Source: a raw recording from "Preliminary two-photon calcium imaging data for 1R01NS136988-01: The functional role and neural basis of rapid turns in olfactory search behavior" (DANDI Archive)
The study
In the fruit fly's central complex, GLNO neurons relay self-motion information through the paired noduli to the EPG compass neurons, which track heading. The authors image left and right GLNO neurons in tethered flying flies during mechanical or visual stimulation simulating rotation at different speeds, to ask how mechanosensation contributes to estimating self-rotation during rapid flight turns (saccades).

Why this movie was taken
It is one of many sessions, not chosen for what it shows; this one is mechanosensory. Female Drosophila, sub-11, 3 days old, UAS-GCaMP7f;UAS-tdTomato x R76E11-Gal4. The two noduli lie one above the other; which is the fly's left is not stated. Left panel: GCaMP7f, brighter when calcium rises. Right panel: tdTomato, an activity-independent reference, same field. The file's channel labels appear swapped; panels were assigned from their dynamics. Excerpt of 59.67 s, 157 frames about 0.38 s apart, each averaging 6 raw frames (15.7 Hz), so faster changes are blurred. Background subtracted, smoothed, enlarged 4x; contrast fixed, separate for each panel; motion and bleaching not corrected. The view may be rotated or mirrored. Scale, stimulus times and wing movements are not given.

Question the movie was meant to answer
Does calcium in the GLNO neurons of each nodulus change during mechanosensory stimulation in flight, and how do the two sides compare?

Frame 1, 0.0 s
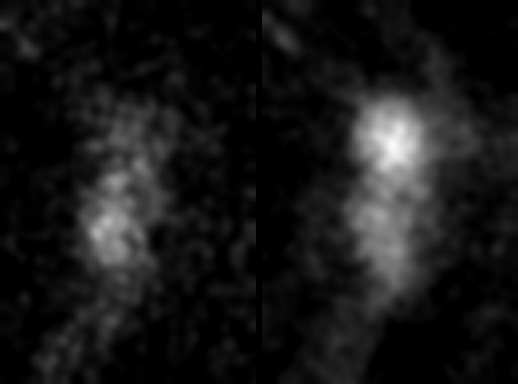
GLNO neurons carry self-rotation signals from the gall and lateral accessory lobe into the paired noduli. Connectome work shows their terminals there contacting PEN neurons, which shift the EPG heading signal around the compass as the fly turns. In the usual model, a turn drives the two sides unequally, and that imbalance tells the compass which way and how fast to move. This experiment asks whether mechanical cues mimicking rotation, probably sensed by antennae, halteres or wings, reach these terminals during flight. Action potentials would open voltage-gated calcium channels there, and GCaMP7f would brighten.

At the start, calcium reporting is modest and uneven. The GLNO terminals of the lower nodulus give the stronger GCaMP7f signal, while those of the upper nodulus are only faintly visible. tdTomato shows the reverse, strongest in the upper nodulus, so low GCaMP7f there cannot be blamed on absent or out-of-focus neurites. The simplest reading is higher calcium on the lower side, although unequal expression of the two reporters could contribute. A faint strand leaving the lower nodulus in both channels is probably GLNO axons. One frame cannot say whether this imbalance is resting tone, a stimulus response or the fly's own turning drive.

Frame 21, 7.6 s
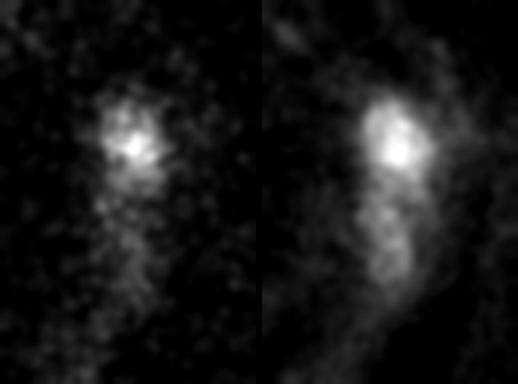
The two GLNO populations repeatedly swap which side is more active, as expected if each nodulus receives its own rotation-related drive. Calcium first rises in the upper terminals, which lead from 1.1 s and hold about twice the lower GCaMP7f signal at 1.5 to 1.9 s. The lower side takes over within about 0.4 s, leading clearly from 2.7 to 3.8 s. By 5 s both are near their dimmest. The upper terminals stir modestly at 6.5 to 6.9 s, dip again, and are bright at 7.6 s while the lower ones stay faint. tdTomato keeps its upper-dominated pattern throughout and changes only slightly, so movement cannot explain the reversals.

This makes unequal expression or a fixed resting bias an unlikely sole cause of the opening imbalance. The lower side's drop within about 1.2 s after 3.8 s fits firing that stops or is inhibited, followed by calcium pumping and buffering. Alternating mechanical rotation is one plausible drive, but without stimulus or wing records, the fly's own turning commands remain equally possible.

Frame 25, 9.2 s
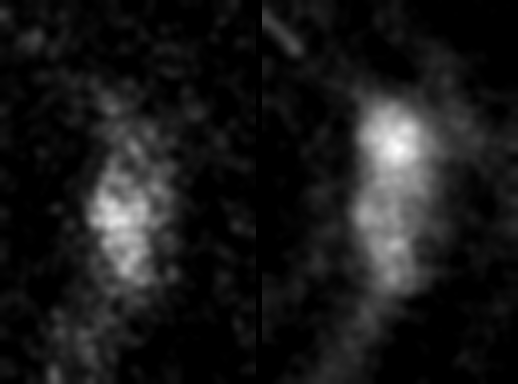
The balance flips back: GLNO terminals in the upper nodulus fall quiet as those in the lower nodulus become active. GCaMP7f in the upper terminals peaks at about 8.0 s, when lower calcium is low, then fades through 8.4 and 8.8 s. The lower terminals stay dim at 8.4 s, begin to rise at 8.8 s and clearly dominate by 9.2 s. tdTomato remains upper-dominated, with only a slight shift toward evenness at the end, too small to explain the exchange.

The decline on one side starts before the rise on the other, so upper firing probably dropped soon after 8.0 s, with calcium clearance and indicator decay making the fall look gradual. This further reversal strengthens the case for opponent drive, perhaps from rotation signals of opposite sign or inhibition between sides. The near-silence of both around 5 s argues against a strict seesaw. Whether the fly was rotated or attempted a turn remains unknown.

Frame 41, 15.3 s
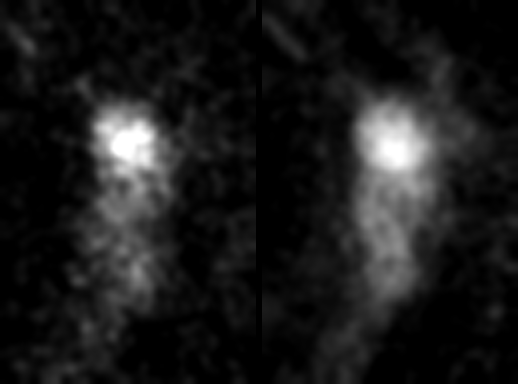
The GLNO terminals of the two noduli are first co-active, then only the lower side stays active, and the interval ends with the upper side strongly dominant. Upper GCaMP7f climbs from 9.6 s, and by 9.9 to 10.3 s both noduli are strongly active with the upper slightly ahead. The upper signal drains away by 11.5 s, while the lower terminals hold a steady high level until about 13 s. After a brief joint dip at 14.2 s, the lower terminals rebound by 14.5 s with the upper ones rising alongside. The upper side leads at 14.9 s and dominates at 15.3 s, about as bright as at 9.9 s, as the lower side fades.

Shared activity and shared decline suggest a common drive, perhaps flight state or stimulus strength, added to a side-specific turn signal; mutual inhibition alone explains this poorly. The lower side's plateau of over two seconds resembles sustained drive more than a brief pulse. tdTomato brightens only slightly in whichever nodulus is active, as expected if a little GCaMP7f light leaks into the reference, and far too little to account for these changes.

The last handover passes through shared activity, whereas the upper bout at 7.6 s followed quiet, so the sides do not step through a fixed sequence.

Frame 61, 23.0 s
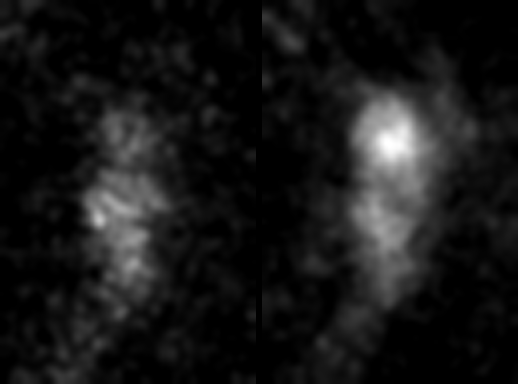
The GLNO terminals of the upper nodulus hold the lead for most of this interval, in repeated bouts, but the lower side takes it briefly early on and again at the end. Both noduli are active at 15.7 to 16.4 s, the upper slightly ahead. The lower terminals lead at 16.8 s as upper calcium falls, and both are modest at 17.2 s. The upper terminals then fire in three bouts, peaking near 18.0, 19.5 and 21.4 s, with dips at 18.3 and 20.6 s between them, while lower GCaMP7f stays near its floor. By 22.2 s the sides are even, and the lower terminals are moderately active and ahead at 22.6 to 23.0 s. tdTomato stays upper-dominated, varying only slightly with the upper bouts.

The second and third upper bouts need no lower bout before them, so they probably reflect renewed drive to one side rather than rebound from opposing inhibition. Successive same-direction rotations or spontaneous turning attempts, one and a half to two seconds apart, could each produce this pattern.

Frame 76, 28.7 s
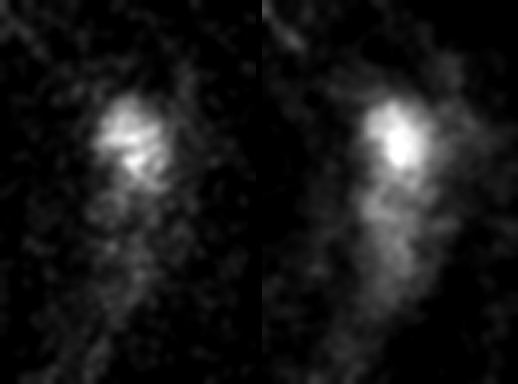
The GLNO populations exchange dominance about five times in under six seconds, faster than before. The lower terminals keep a modest lead through 24.5 s, the upper ones take over within about 0.4 s at 24.9 s, and both are weak and nearly even by 26.0 s. The lower side is strongly active at 26.4 s, the upper passes it at 26.8 to 27.1 s, and the lower dominates again at 27.5 s. By 28.7 s GCaMP7f is strong in the upper terminals and faint in the lower ones. tdTomato brightens slightly in the upper nodulus with that peak, too little to matter and with no counterpart to the lower side's collapse.

That collapse within 1.2 s implies lower firing fell soon after 27.5 s, just as upper drive grew. Exchanges this close together suggest quick alternation of the underlying turn signal, imposed or self-generated, and at this sampling some may be blurred into apparent co-activity.

Activity is also uneven within the lower nodulus: one margin stands out at 23.0, 26.4 and 27.5 s, rising with the rest of the nodulus. tdTomato is also somewhat brighter there, so denser terminals probably contribute as well as higher calcium.

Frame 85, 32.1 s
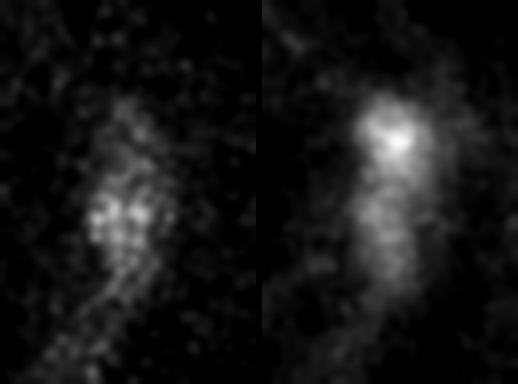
The GLNO terminals of the upper nodulus fire in two separate bouts before activity passes to the lower side. Upper GCaMP7f falls sharply between 28.7 and 29.1 s, and both noduli are dim and nearly even at 29.8 s. The upper terminals surge again within about 0.4 s and stay high at 30.2 to 30.6 s while the lower ones stay faint. That bout then loses about half its height within about 0.4 s. Both sides are weakly active at 31.4 s, and the lower terminals lead by 32.1 s. Drops this quick approach GCaMP7f's own decay, so upper firing probably stopped abruptly each time. As near 20 s, the upper side recovers without an intervening lower bout, favouring brief pulses of renewed drive, sensory or self-generated.

The strand leaving the lower nodulus brightens with its terminals at 32.1 s, while tdTomato there does not. This suggests that calcium rises along axons supplying the active lower side, probably because spikes travel through them. tdTomato varies slightly in the upper nodulus, too little to explain the bouts.

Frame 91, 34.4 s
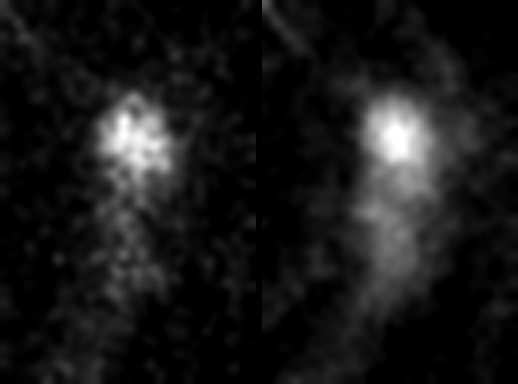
The GLNO terminals of the lower nodulus stay active for over a second, then hand dominance quickly to the upper side. Lower GCaMP7f is strongest at 32.5 s, stays ahead through 33.3 s, and weakens by 33.7 s while upper terminals are still faint. The upper terminals then light up within about 0.4 s, and by 34.4 s dominate strongly as the lower side fades.

As near 9 s, though in the opposite direction, the active side declines first. One drive probably ends before the other takes over, as a rotation or turning effort slowing and reversing might produce; this sampling cannot exclude inhibition between sides.

The lower strand's GCaMP7f also fades by 34.4 s although tdTomato still shows it, supporting activity-linked axonal calcium. tdTomato again brightens slightly in the upper nodulus at the peak, in proportion to its GCaMP7f, so light leaking from GCaMP7f into the reference is a likelier cause than movement and would not inflate the calcium signal.

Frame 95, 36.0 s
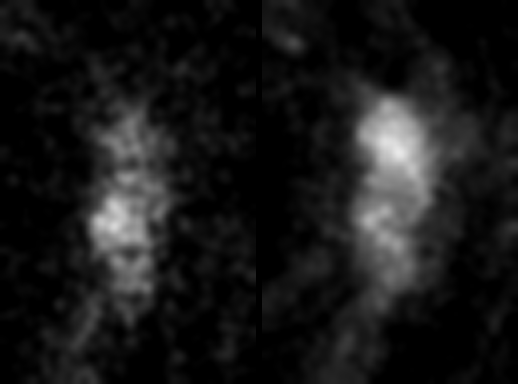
The GLNO terminals of the upper nodulus end their bout, both sides pass through about a second of weak activity, and the lower side then takes over. Upper GCaMP7f drops steeply by 34.8 s and fades more slowly through 35.6 s, with the lower terminals still faint. The lower terminals then brighten within about 0.4 s, and their strand becomes more distinct at 36.0 s, again suggesting spiking axons. Because the lower rise follows this lull, release from upper-side inhibition alone would have to be slow. A new opposite drive is simpler, whether imposed rotation or a turning effort.

The most active patch again lies along one margin of the lower nodulus. tdTomato shows a modest brightening there too, which fits a little GCaMP7f light reaching the reference from the most active terminals, on top of somewhat denser neurites. Upper tdTomato barely changes as upper calcium gives way to lower, so movement is unlikely to explain the reversal.

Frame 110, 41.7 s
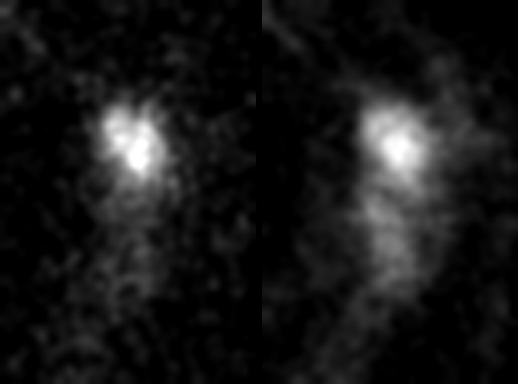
The GLNO terminals of the lower nodulus end their bout, the upper side fires briefly and weakly, both populations go quiet, and the upper side then fires strongly. Lower GCaMP7f stays high until 37.5 s and falls to near its floor within about 0.8 s. The upper terminals take a clear but short lead at 38.2 s, fade through 38.6 s, and both noduli are dim and nearly even at 39.0 to 39.8 s. The lower strand stays visible through 37.9 s as its terminals fade, then dims, consistent with dwindling axonal spiking.

Upper calcium then sits at a low plateau for just over a second from 40.1 s, and doubles within about 0.4 s to become intense by 41.7 s while the lower side remains faint. The lower bout ended more than three seconds earlier, so rebound from lower-side inhibition is unlikely. A fresh drive fits better, perhaps a stronger rotation or turning effort added to a weak one already under way. tdTomato changes little through the lull and the peak.

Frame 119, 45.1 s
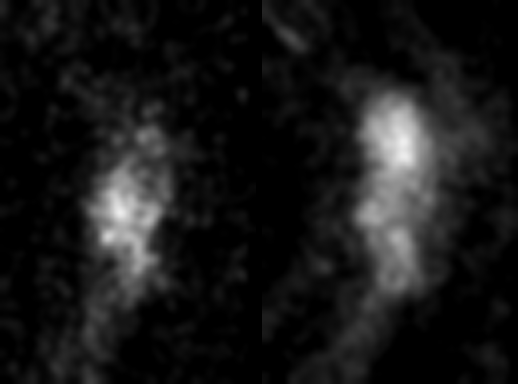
The GLNO terminals of the upper nodulus stop firing, both populations idle for about a second and a half, and the lower side then becomes strongly active. Upper GCaMP7f is still high at 42.1 s but has collapsed by 42.8 s, and both noduli stay weak and nearly even through 44.4 s. Both begin to rise at 44.7 s, and the lower terminals alone surge by 45.1 s, with their strand brightening too, as expected if spikes travel along those axons.

A lull again separates bouts on opposite sides, this time from upper to lower. Balanced low activity probably reflects little net turn signal, which in the usual model would leave the compass still. Separate opposite pulses, imposed or self-generated, explain this better than reciprocal inhibition alone.

Upper tdTomato rises slightly with the upper bout and declines as it ends, and lower tdTomato rises slightly with the lower surge. Each follows its own nodulus, as expected if some GCaMP7f light leaks into the reference; movement of the whole tissue would not choose sides this way.

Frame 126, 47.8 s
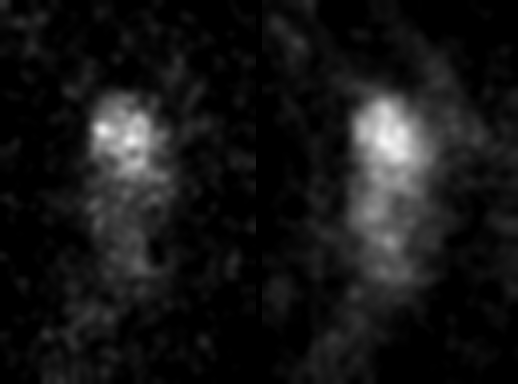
The GLNO terminals of the lower nodulus sustain their bout for about 0.8 s, both populations then wind down, and the upper side fires abruptly. Lower GCaMP7f remains high through 45.9 s, with its axonal strand also bright. By 46.7 s it has fallen sharply, leaving both noduli modestly active with a slight upper lead. Both fade further to near-silence at 47.4 s, and the upper terminals then surge within about 0.4 s.

The small upper signal at 46.7 s dwindles before this surge, so the handover is not one smooth transfer. A weak shared or upper drive probably lapsed before a stronger pulse arrived, from either rotation or turning effort.

Upper tdTomato is as bright at 46.7 s, when calcium is modest, as at the surge, so movement is a poor explanation for the surge. At 45.9 s the same lower margin is again the brightest part of that nodulus; it keeps its usual ratio to the rest, so it looks like a consistently stronger patch and not a separate event.

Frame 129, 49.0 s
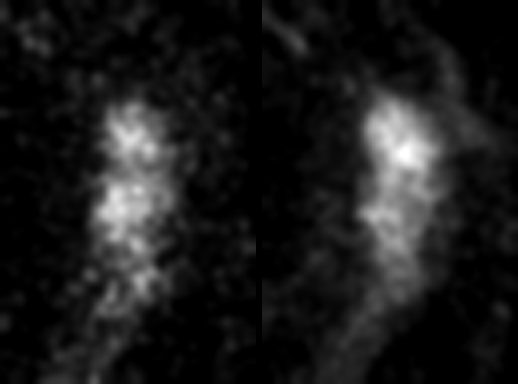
The GLNO terminals of the upper nodulus reach peak activity, then the lower side joins them without the lull seen before many earlier handovers. Upper GCaMP7f is intense at 48.2 s while the lower terminals stay faint. By 48.6 s the upper signal has begun to fall and the lower side is rising, and by 49.0 s the two are nearly even. Upper calcium fell faster in several earlier bouts, so some upper firing probably continues, although indicator decay adds to the overlap. As around 10 and 16 s, co-activity suggests a shared drive added to an opposite turn signal, and argues against strict mutual inhibition.

The lower strand already brightens at 48.6 s, when tdTomato there has hardly changed, which again fits calcium rising along the axons of the lower side; by 49.0 s tdTomato in the strand is also a little stronger, so a small focal shift may add to it. Upper tdTomato peaks with GCaMP7f at 48.2 s, by the small amount expected from GCaMP7f light leaking into the reference.

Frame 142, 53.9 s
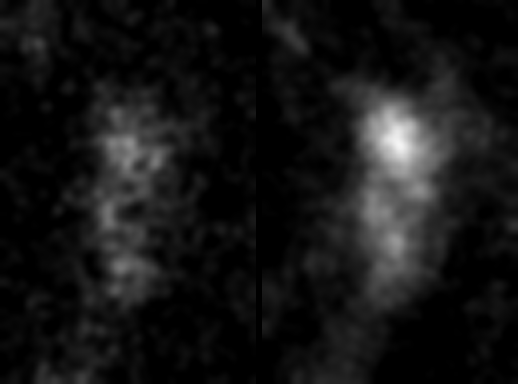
The GLNO populations are co-active in two episodes, and the lower side then fires alone in one of its strongest bouts. GCaMP7f stays high in the lower nodulus from 49.0 to 50.5 s while the upper signal declines gradually from the shared level. The upper terminals then recover within about 0.4 s, and both sides are strongly active at 50.9 to 51.6 s. By 52.4 s upper calcium has collapsed, and at 52.8 s the lower terminals reach their highest level so far, nearly three times the upper signal. That bout is brief: both sides are modest and nearly even by 53.2 to 53.9 s.

The joint activity resembles that near 10 s and supports a shared drive, perhaps a change in flight effort or a bilateral mechanical cue such as vibration or airflow. In the usual model, balanced input to the two sides would move the compass little. The lower burst straight out of shared activity shows a side-specific signal riding on top.

tdTomato rises only slightly in both noduli at the joint peak, in proportion to their GCaMP7f, so leakage into the reference accounts for it and movement does not readily explain these changes.

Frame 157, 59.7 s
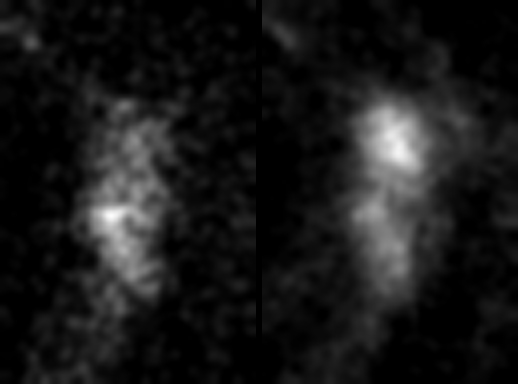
The GLNO populations go on alternating, and the last exchanges overlap instead of leaving one side silent. A brief upper bout at 54.3 s fades to joint quiet at 55.1 s. GCaMP7f then surges in the lower terminals by 55.4 s and stays high through 56.2 s while the upper ones remain faint. The lower bout fades by 57.0 s, and the upper terminals fire within about 0.4 s, at 57.4 s. The lower side rejoins to match them at 58.1 s, the upper leads again at 58.5 to 58.9 s with lower calcium still moderate, and the lower side regains dominance by 59.7 s. Some shared drive therefore probably persists beneath opposing turn signals.

The lower strand stays bright at 58.9 s during upper dominance, but lower calcium is moderate and between two of its own peaks. Over the recording the strand follows the lower nodulus and not the upper, so it probably carries the lower side's axons; GLNO neurons supply the nodulus of their own side (PMC6283239). tdTomato remains upper-dominated, ruling against movement as the main cause.

Across the recording, each nodulus changes repeatedly, often in opposition but not as a strict seesaw. Without stimulus or wing records, mechanosensory and self-generated turning drives remain inseparable.

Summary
GLNO neurons bring self-rotation signals into the paired noduli, where connectome work shows them contacting PEN neurons that shift the EPG heading signal. Nodulus inputs of this class are thought likely to be inhibitory (PMC9477501), so an active side may suppress its PEN targets. In the usual model, unequal left and right drive moves the heading signal. GCaMP7f here reports calcium in the terminals, probably entering through voltage-gated channels during firing.

Calcium leaned to the lower nodulus at 0 s, then the lead changed hands more than twenty times. The upper side led at 1.9, 8.0, 15.3, 18 to 21.8, 28.7, 34.4, 41.7 and 48.2 s; the lower at 3.1, 9.2, 12.2, 26.4, 27.5, 32.5, 36.3, 45.1, 52.8 and 56.2 s. Many bouts rose or collapsed within about 0.4 s. Some handovers passed through joint quiet lasting about a second, near 5 to 6, 39 and 44 s, and the upper side fired three bouts in succession near 20 s. Both sides were strongly active together near 10 s and, on and off, from 48.6 to 51.6 s. Overall the two sides were only weakly anticorrelated (r about -0.2). This suggests opposing turn signals added to a shared drive, rather than a strict seesaw. tdTomato favoured the upper nodulus throughout; its small rises followed GCaMP7f in whichever nodulus was active, as light leaking into the reference would, so movement does not explain the reversals.

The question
This movie answers the question partly. GLNO calcium clearly changes in both noduli during the session, and the sides often oppose each other: the upper leads strongly at 34.4 and 48.2 s, the lower at 45.1 and 52.8 s, while tdTomato stays upper-dominated. They can also be jointly quiet (39.0 s) or jointly active (9.9 and 51.3 s), so opposition is not obligatory. Whether mechanical stimulation causes these changes is not shown, because neither stimulus times nor wing movements are available, and the exchanges follow no single clear rhythm that would betray a stimulus. The fly's own turning could contribute. A second mechanosensory session from the same fly and one visual session from another fly also show alternating sides, so alternation by itself does not identify mechanosensory drive. Response delay, speed tuning and which side prefers which direction cannot be judged. Nor can amplitudes be compared fairly, given unequal labelling and a reference channel that probably receives some GCaMP7f light.

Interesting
First, the two sides rise together near 10 s and again around 49 and 51 s, with tdTomato rising only by the small amount that leakage predicts. This could mean a shared drive from flight effort, arousal or airflow. I am fairly confident of the co-activity, but not of its cause. Recording wingbeat amplitude and airflow, then correlating them with the sum and difference of the two signals, would test it.

Second, bouts often start after joint quiet or repeat on one side, as near 20, 30, 41.7 and 45.1 s. This favours separate pulses of drive over simple release from mutual inhibition; confidence is moderate. Silencing one side while imaging the other at full frame rate, with rotation timing known, would test it.

Third, calcium in the strand leaving the lower nodulus follows that nodulus closely and the upper one not at all. It therefore probably contains the axons of one side only, as expected for neurons that supply the nodulus of their own side (PMC6283239). Confidence is fairly high for the coupling, moderate for the anatomy. Labelling GLNO neurons on one side alone, and following the strand through a stack, would test it.

